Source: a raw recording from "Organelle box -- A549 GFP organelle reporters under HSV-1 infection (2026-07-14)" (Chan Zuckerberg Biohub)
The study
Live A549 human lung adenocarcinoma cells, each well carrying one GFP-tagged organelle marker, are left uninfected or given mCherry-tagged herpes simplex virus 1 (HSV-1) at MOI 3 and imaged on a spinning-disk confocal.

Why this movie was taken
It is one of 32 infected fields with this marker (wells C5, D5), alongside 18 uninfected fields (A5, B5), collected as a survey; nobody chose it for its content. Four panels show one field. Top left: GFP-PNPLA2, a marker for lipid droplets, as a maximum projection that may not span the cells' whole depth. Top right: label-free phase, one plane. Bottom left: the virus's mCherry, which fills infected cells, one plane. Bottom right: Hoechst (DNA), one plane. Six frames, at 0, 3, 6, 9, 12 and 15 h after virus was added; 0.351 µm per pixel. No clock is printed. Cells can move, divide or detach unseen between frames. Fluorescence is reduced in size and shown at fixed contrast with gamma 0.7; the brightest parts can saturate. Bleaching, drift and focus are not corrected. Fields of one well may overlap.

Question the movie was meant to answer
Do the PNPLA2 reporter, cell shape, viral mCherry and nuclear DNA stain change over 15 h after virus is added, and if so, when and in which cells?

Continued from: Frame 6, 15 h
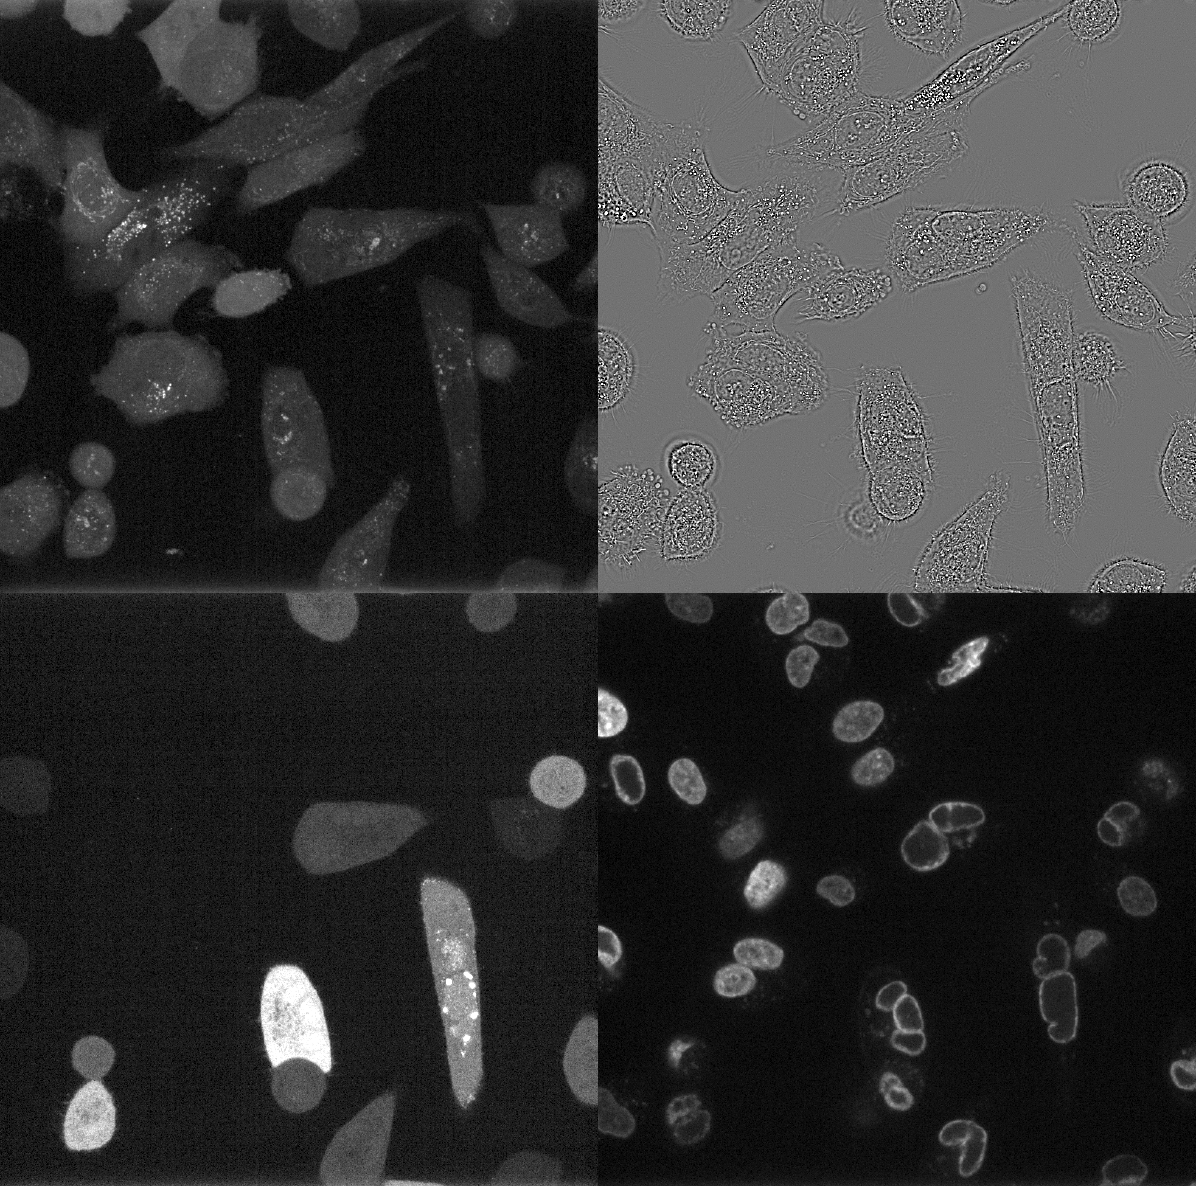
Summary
HSV-1 enters the nucleus, expresses genes in a cascade and builds replication compartments that displace host chromatin, a process tied elsewhere to the compartments' expansion [PMC6832731]. Here A549 cells started mostly flat, with PNPLA2 on droplet-like puncta over a diffuse pool. By 3 h, several cells, including the central binucleate one, had contracted on retraction fibres without detectable mCherry. Viral expression became faintly visible at 6 h, was clear in several cells by 9 h, and strengthened and reached more cells through 15 h. From 6 h, nuclei in many of these cells lost interior Hoechst and kept a thin rim, and some swelled, probably as replication compartments grew. Cell cover fell from about 66% to 32% as cells rounded and narrowed, and at least one infected cell was lost between 9 and 12 h; three uninfected fields gained cover instead. PNPLA2 did not vanish uniformly: puncta became fewer or dimmer in some cells but clumped in the binucleate and lower-middle cells. Much of the left-hand group stayed mCherry-negative with textured chromatin, so infection was unsynchronised, perhaps through differences in genome dose, entry time or permissiveness, with later spread possible. Onset differences of hours occur even at higher doses in other work [PMC5671993].

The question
Largely yes for mCherry, DNA stain and shape; not clearly for PNPLA2. mCherry is absent at 0 and 3 h, faint at 6 h and clear at 9–15 h. Chromatin-rimmed or patchy nuclei appear from 6 h, in mCherry-positive cells or shortly before their reporter does: in the elongated cell (6, then 9 h) and in the left-edge and top-right cells (9, then 12 h). Hollow nuclei of this kind were essentially absent from two uninfected fields examined. Shape changes slightly by 3 h and strongly by 6 h. Cover roughly halves by 15 h in this and two other infected fields, while it rises in three uninfected ones, so retraction goes with the infected wells. It also affects mCherry-negative cells, where lagging reporter, neighbour signals or stress remain possible. PNPLA2 punctate signal declines, but it roughly halves in uninfected fields too, and diffuse signal dims in both; bleaching could contribute. Clumps form in some infected cells (9–15 h) and in a negative left-hand cell, so a viral effect on the reporter is unproven and needs per-cell tracking through the full cell depth.

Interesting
1. Nuclear clearing and mCherry level are uncoupled. Both nuclei of the binucleate cell emptied by 9 h, yet its mCherry levelled off by 12 h at about an eighth of what the lower-middle cell reached by 15 h. Late expression may be limited, or cell thickness may alter signal. Moderate confidence in the pattern, low in the cause; test with ICP8 and late-protein staining plus volumetric mCherry.

2. The elongated pair shares mCherry throughout one outline, and its smaller nucleus hollowed at 12–15 h, after the larger one was patchy at 6 h and emptied at 9 h. Virus may have reached a second nucleus through fused cytoplasm. Low to moderate confidence, because overlap remains possible and one of the pair's three nuclei went missing between 6 and 9 h; test with a membrane dye, z-stacks and mixed cells carrying different cytoplasmic labels.

3. In this field that cell alone, among clear positives, develops large mCherry spots around its nucleus, growing from 9 to 12 h. Bright spots also appear in several cells of another infected field, so this is a recurring minority pattern. They could be lysosomal reporter, aggregates or an assembly site. High confidence in the spots, low in their identity; test with LAMP1, capsid and glycoprotein staining, and a lysosomal inhibitor.

